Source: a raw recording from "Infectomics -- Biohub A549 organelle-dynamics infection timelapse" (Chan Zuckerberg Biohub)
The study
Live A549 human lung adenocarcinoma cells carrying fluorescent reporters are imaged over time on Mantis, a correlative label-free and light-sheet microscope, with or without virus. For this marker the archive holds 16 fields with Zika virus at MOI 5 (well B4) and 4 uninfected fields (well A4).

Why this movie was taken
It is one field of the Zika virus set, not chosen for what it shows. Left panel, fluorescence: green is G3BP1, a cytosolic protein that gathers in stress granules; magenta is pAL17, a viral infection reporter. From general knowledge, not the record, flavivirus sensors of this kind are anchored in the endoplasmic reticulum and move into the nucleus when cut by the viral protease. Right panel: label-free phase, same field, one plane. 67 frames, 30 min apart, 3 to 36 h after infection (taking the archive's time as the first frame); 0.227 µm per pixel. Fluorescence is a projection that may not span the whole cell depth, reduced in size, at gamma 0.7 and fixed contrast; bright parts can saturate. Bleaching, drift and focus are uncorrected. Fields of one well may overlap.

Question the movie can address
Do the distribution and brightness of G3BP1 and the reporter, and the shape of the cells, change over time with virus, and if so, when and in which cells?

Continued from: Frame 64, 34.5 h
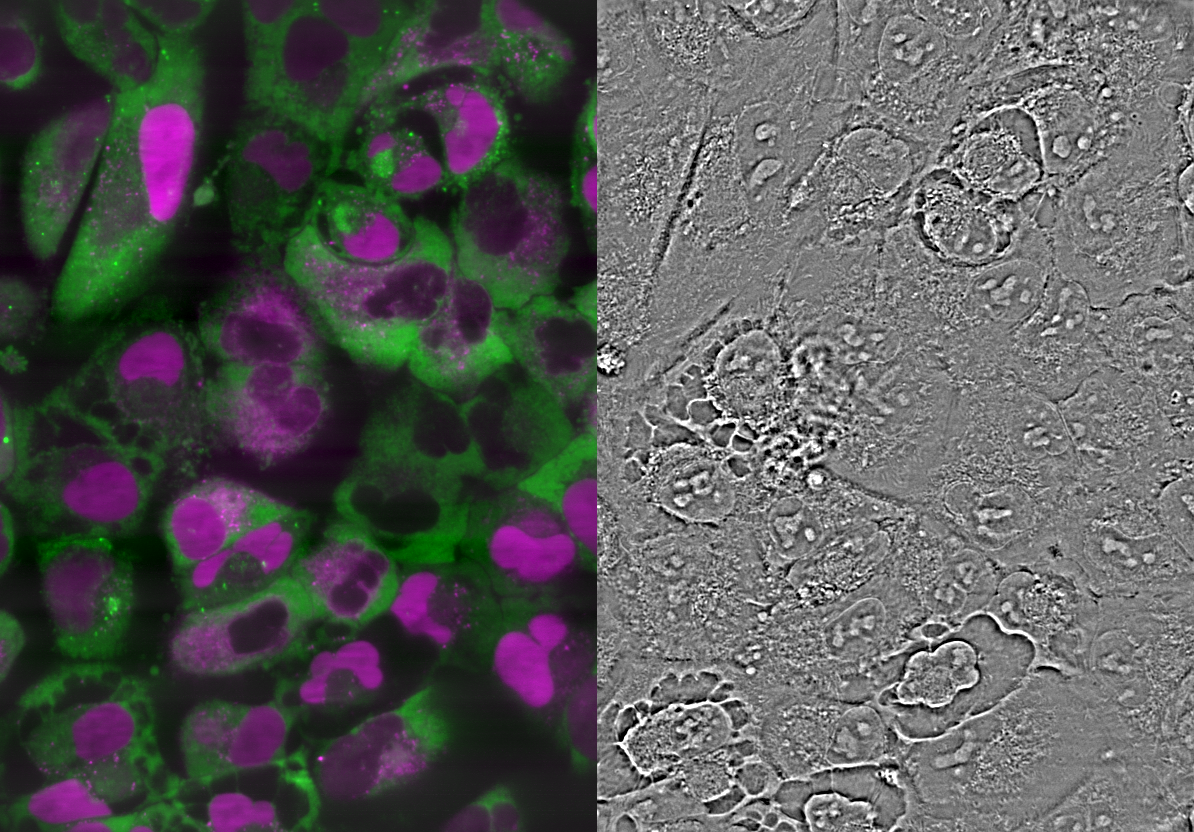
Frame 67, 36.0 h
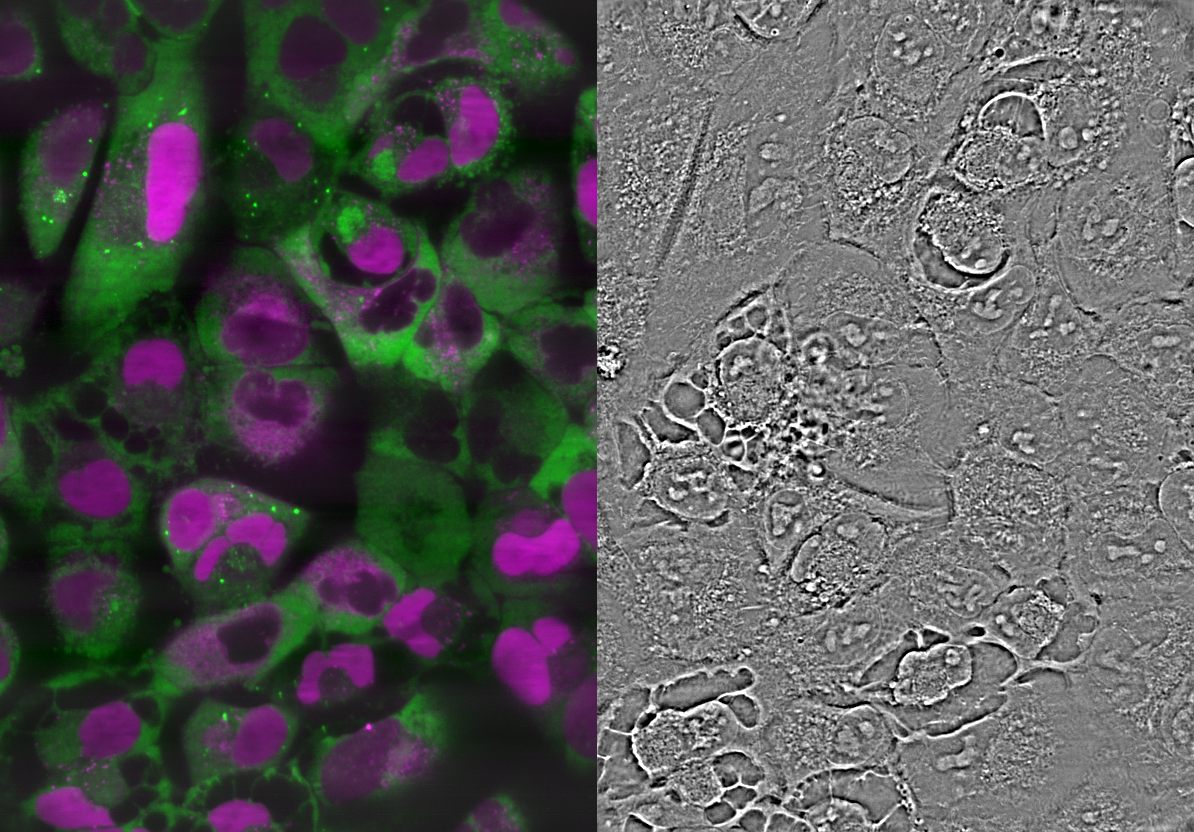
Protease-positive cells carry vacuoles and G3BP1 foci as the movie ends, while dim cells still divide. Foci persist in the lower daughter beside the debris, and its rounded neighbour, which had few at 34.5 h, shows brighter ones by 36.0 h, with nuclear pAL17 retained in both; scattered foci are also present in the elongated cell and its neighbours. Translational stress is plausible, although aggregates are not excluded. In the side cell, the perinuclear foci fade after 35.0 h, suggesting partial dispersal or movement out of focus.

Compartments near the debris and the lower edge keep swelling. In the upper cluster, the G3BP1-poor crescent around a compact, pAL17-positive cell is thin at 34.5 h, open at 35.0 h and wide at 36.0 h, pressing into a dim neighbour. A thin G3BP1-containing rim appears to lie outside it, and other positive cells have similar compartments, so a giant vacuole within one cell is at least as likely as cell-in-cell enclosure.

A pAL17-dim cell, nucleus intact at 35.5 h, has G3BP1 throughout around a faint chromosome-like patch by 36.0 h, so it has probably entered mitosis. In two uninfected fields filmed over the same hours, nuclei stay pAL17-dim and no comparable vacuolation or scattered foci is apparent, which supports infection as the cause here, although damage remains uneven from cell to cell.

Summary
Zika protease, made from the viral polyprotein, probably frees pAL17 to enter nuclei, while G3BP1 reports cytosolic organisation and condensation. From 3 to about 12 h, pAL17 stayed mainly in perinuclear puncta, G3BP1 was diffuse, and cells crawled, spread and divided. Nuclear pAL17 then rose asynchronously: in the elongated cell from 12.5 to 13 h, the central lobed cell from about 13.5 h, its perinuclear-mass neighbour (a daughter of the first division seen) from about 16 h, a cluster pair by 19 to 19.5 h, and others by 22.5 h. The central cell divided at 20.5 to 21.5 h, and both daughters re-imported the reporter. G3BP1 foci appeared briefly in an edge cell and a side cell at about 18.5 to 19 h, lastingly in the perinuclear-mass cell from about 21.5 h, and in more positive cells by 36 h. Vacuolation surrounded a cluster pair from about 24 h, began near the lower edge by 30 h and was widespread from 32 h. Two positive cells broke down between 28 and 30.5 h, while others survived with bright nuclei. Dim cells kept dividing, so the response remained uneven.

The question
Largely yes. Reporter distribution clearly changes: nuclei dim at 3.0 and 9.0 h become bright one by one (14.5, 22.5 and 36.0 h), and filling of both daughters' nuclei after mitosis supports a real soluble pool. In two uninfected fields, typical nuclei stay no brighter than their surrounding cytoplasm and the reporter fades overall, so imaging alone does not produce the rise. A second Zika field from the same well shows bright nuclei, foci and vacuoles too. G3BP1 changes later and in fewer cells, forming foci from about 18.5 to 19 h, but stress granules are not distinguished from other condensates. Its overall brightness is less readable because bleaching and thickness are uncorrected. Shape changes most clearly late, as vacuolation (24 to 36 h) and collapse (28 to 30.5 h), mainly in positive cells. Lobed nuclei, blebbing daughters and shed droplets also occur without virus and are not evidence of infection. One well per condition limits the comparison.

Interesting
First, a pAL17-positive cell completed mitosis, and both daughters were positive within an hour. Infection may therefore spread by inheritance as well as by new entry. The division is certain, but inheritance of replicating virus is not, since cleaved reporter alone could be passed on. Lineage tracking with viral RNA or NS3 staining would test it.

Second, positive cells were damaged in two ways. Two fragmented or collapsed within 30 to 60 min without large vacuoles beforehand, whereas cells with large G3BP1-poor compartments kept nuclear pAL17 to the end, in one case for about six hours. Zika is reported to cause both apoptosis and ER-derived, paraptosis-like vacuolation (PMC6971992), so two death routes may coexist. I am confident of the contrast, but not of ER origin or mechanism, and no extensively vacuolated cell was seen to die. An ER-lumen marker, a membrane-integrity dye and caspase inhibition would help.

Third, G3BP1 gathered in perinuclear masses as well as scattered foci: in the perinuclear-mass cell from about 16 h, and as bright bodies in two compact cluster cells from about 32.5 h. G3BP1 has been found in Zika replication complexes and promotes viral RNA synthesis (PMC6613768), so some of this redistribution could be recruitment by the virus and not stress. Confidence is low to moderate, because crowded organelles or aggregates could look alike. Staining for double-stranded RNA, envelope protein and a second stress-granule protein would distinguish them.

